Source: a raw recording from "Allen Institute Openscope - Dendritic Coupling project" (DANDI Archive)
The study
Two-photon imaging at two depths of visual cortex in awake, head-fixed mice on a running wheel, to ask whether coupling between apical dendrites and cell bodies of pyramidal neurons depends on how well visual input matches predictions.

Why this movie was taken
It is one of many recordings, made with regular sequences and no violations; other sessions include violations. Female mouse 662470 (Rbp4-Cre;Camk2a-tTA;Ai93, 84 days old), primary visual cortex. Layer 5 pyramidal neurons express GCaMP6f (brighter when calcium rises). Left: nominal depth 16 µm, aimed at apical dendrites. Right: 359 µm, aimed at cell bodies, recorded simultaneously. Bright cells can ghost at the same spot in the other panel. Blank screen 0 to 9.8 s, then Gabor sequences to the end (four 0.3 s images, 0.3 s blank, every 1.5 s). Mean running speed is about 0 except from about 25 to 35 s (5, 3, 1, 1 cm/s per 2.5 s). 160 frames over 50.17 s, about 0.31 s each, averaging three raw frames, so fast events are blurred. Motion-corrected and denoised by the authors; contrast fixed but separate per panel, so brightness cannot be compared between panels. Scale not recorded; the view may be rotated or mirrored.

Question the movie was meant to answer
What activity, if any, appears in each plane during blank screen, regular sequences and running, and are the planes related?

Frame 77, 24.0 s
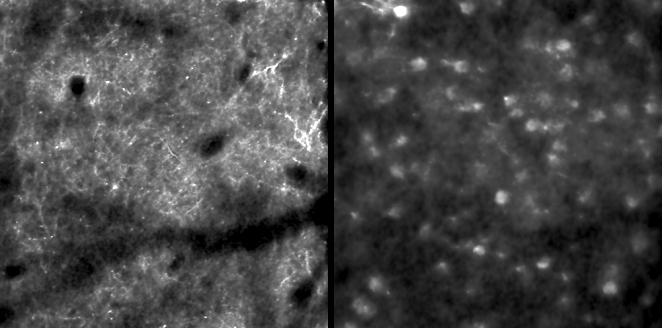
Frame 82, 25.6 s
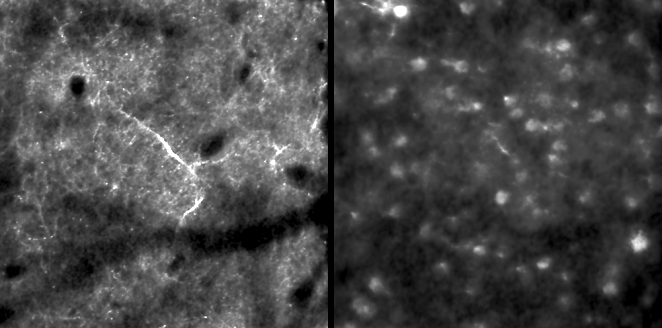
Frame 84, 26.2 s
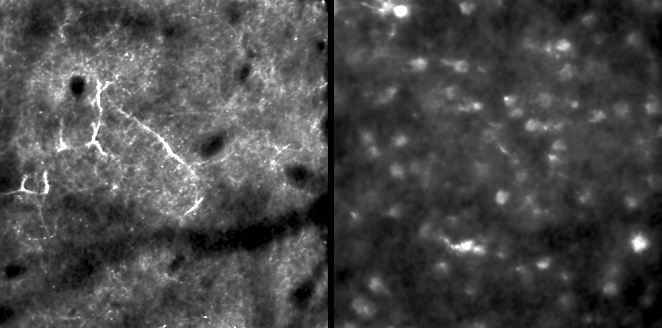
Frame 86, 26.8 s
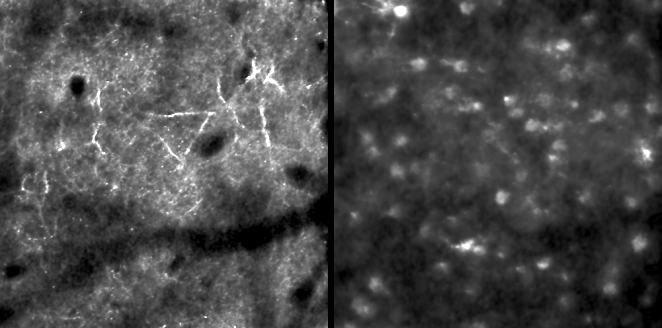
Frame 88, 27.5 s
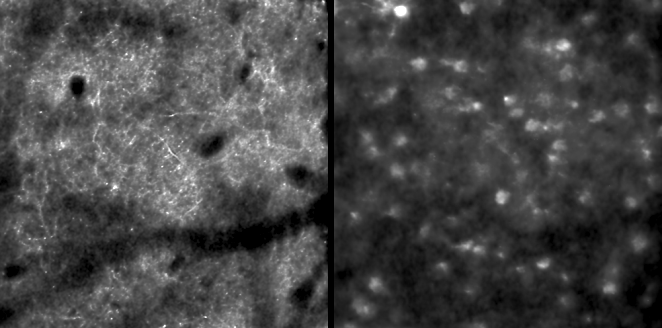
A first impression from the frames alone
Four candidate tuft-soma pairs are displaced in the same direction, as if apical trunks share one tilt. The notes judged pairs by timing and ghosting only. On the contact sheets, each of the four deep partners lies displaced from the middle of its tuft in the same diagonal sense: toward the broad vessel and toward the field side that holds the narrow vessel. The shift is roughly a third to nearly half of the panel width. A common direction is expected if apical trunks run parallel but oblique to the optical axis. The rule makes predictions. Partners of the 24.0 s tuft (at that side edge) and of the 35.7 and 37.9 s tufts (beyond the broad vessel) would fall outside the deep field, which could explain why they looked unpaired. Tufts of the 32.5, 32.8, 41.3, 45.8 and 48.6 s somata would fall outside the shallow field. It also counts against the long-active soma and the round-vessel segments being one cell, because their displacement is roughly opposite. This is inference from four hand-judged pairs with extended tufts. Field borders also bias which offsets can be seen, and a lateral offset between planes would give the same pattern.

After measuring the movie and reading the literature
Surface branches sit sideways from their cell bodies
In all 4 pairs in this movie where surface branches and a deep cell lit up together, the deep cell lay sideways in the same diagonal direction, most simply because the neurons' main stems run at a slant to the microscope's line of sight, although no stem was traced.

Layer 5 pyramidal neurons send an apical trunk to a tuft beneath the pia, and a strong event should light tuft and cell body together. The first reader saw four such candidate pairs, all displaced the same way.

What is seen: 4 of 4 pairs hold. Each tuft matches one deep cell at r 0.85-0.97, while mismatched combinations stay at or below 0.19; the ambiguous 42.0 s pair is settled by two joint events. Displacements span 33-60 degrees, and random partners drawn from real soma positions align this well with P=0.0009. The next day in the same mouse 7 of 7 pairs agree, including 4 of 4 not involving re-seen tufts (P=0.0008). Another mouse gives 7 of 7, with more chance links expected. A third session of the first mouse is not significant and two other mice are swamped by ghosts. The repeats depend on one-to-one matching; a looser detector dominated by bursts showed no common direction there.

What is not seen: no trunk was traced, and there is no z-stack. Processes around deep somata gave no common direction. Tufts A, B and D reappeared next day and their partners, 44 um shallower, lay nearer the tuft, as slanted trunks predict; but the whole deep plane had moved with them, and on day 93 it moved 21 px for a 12 um nominal depth change. That movement therefore cannot tell slant from a changed scan offset. The main evidence for slant is that the vessel shadow is in register between planes: zero-shift r 0.29-0.40, reached by 0, 1 and 0 of 72 displaced controls. It relies on the crosstalk estimate, and a peak-search version failed its control. I give slant about 0.7 and scan offset about 0.18.

The further claims are mixed. The named unpaired tufts and somata fall outside the opposite field, but 5 of 14 unpaired tufts and 7 of 16 soma events should have had visible partners. The long-active soma and round-vessel segments share a time course at the edge of the null, so tilt does not separate them.

Processing: three-frame averaging could hide short lags and merge cells firing within 0.31 s; denoising and motion correction could smooth traces. None of these would create a shared spatial direction. Cropping restricts visible offsets, which the soma-position null includes. A 50 s excerpt leaves only four pairs.

Nearest opened paper, PMC6974354, already links L5 tufts and somata across planes with tracing. New here is only the shared displacement direction: ordinary geometry, useful for choosing planes.

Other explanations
1. Lateral offset between scanned planes (about 0.18): predicts a common shift. Against: vessel shadow in register, though r falls from 0.38 to 0.23 as the assumed crosstalk is varied by 30%, and my search-for-the-peak version of this test failed its positive control (it recovered only one of six imposed displacement settings, the (-60,-60) setting in 15985408). For: alignment of planes changes about 20 px between days. Same-spot ghosts do not test it, because crosstalk follows scan time (inference).
2. Chance plus field-border bias (about 0.05): P about 0.001 with real soma positions; independent next-day pairs P=0.0008.
3. Different neurons firing together (about 0.07): A-C are in one running-onset burst but rise in distinct frames with cross-correlations <=0.19; D is separate. Does not predict one direction.
4. Crosstalk: real (A's shallow branch ghosts at (168,148); about 0.06 of shallow signal), but at the same spot, so it cannot make displaced pairs.
5. A possible counterexample: the long-active soma (57,8) and thin beaded segments (108,82)-(129,93) share a two-humped time course (r 0.82 and 0.79; null 95% 0.78, max 0.81) with opposite displacement. Borderline; may be an axon of the same cell (inference) or co-activity. The reader's use of tilt to exclude them as one cell is not supported.

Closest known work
Nearest opened: PMC6974354 (passages): semi-simultaneous imaging of soma, trunk and tuft of sparse mouse V1 L5 neurons, highly correlated tuft and soma events, neurons reconstructed from z-stacks and drawn in coronal and horizontal view. Same: tuft events locked to the soma across planes. Different: identity known by tracing; no population direction of tuft-soma displacement in the passages read. Left as new: only a common displacement direction recovered from timing in dense labelling.
PMC10860604 (opened, passages) and PMC10192216 (opened, passages): single-plane predecessors, no tuft-soma pairing.
PMC13537764 (abstract only): frontal L5 tuft versus soma encoding. PMC6363184 (abstract only): multiplane method.
Searches for slanted apical dendrites relative to the imaging axis returned no report of this.

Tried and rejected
Whole-field spatial cross-correlogram: lower-right lobe, but z inflated by a few bursts; not used as the test. Non-exclusive pair detector: in 15985360 R 0.28 and in 15985408 R 0.25, i.e. no common direction, because bursts and ghosts create false links; one-to-one matching with ghost exclusion replaced it, so the repeats depend on that choice. Average deep-soma image as trunk-direction test: negative in all 6 movies. Re-finding tufts in 15985408: none reactivated (pattern r <=0.22); C was not convincingly re-found in 15985360 (r 0.28). Next-day partner movement as a trunk trace: demoted, whole-plane shift confounds it. Shadow peak search: failed positive control; replaced by zero-shift test against displaced controls. Ghost position as plane registration: rejected.

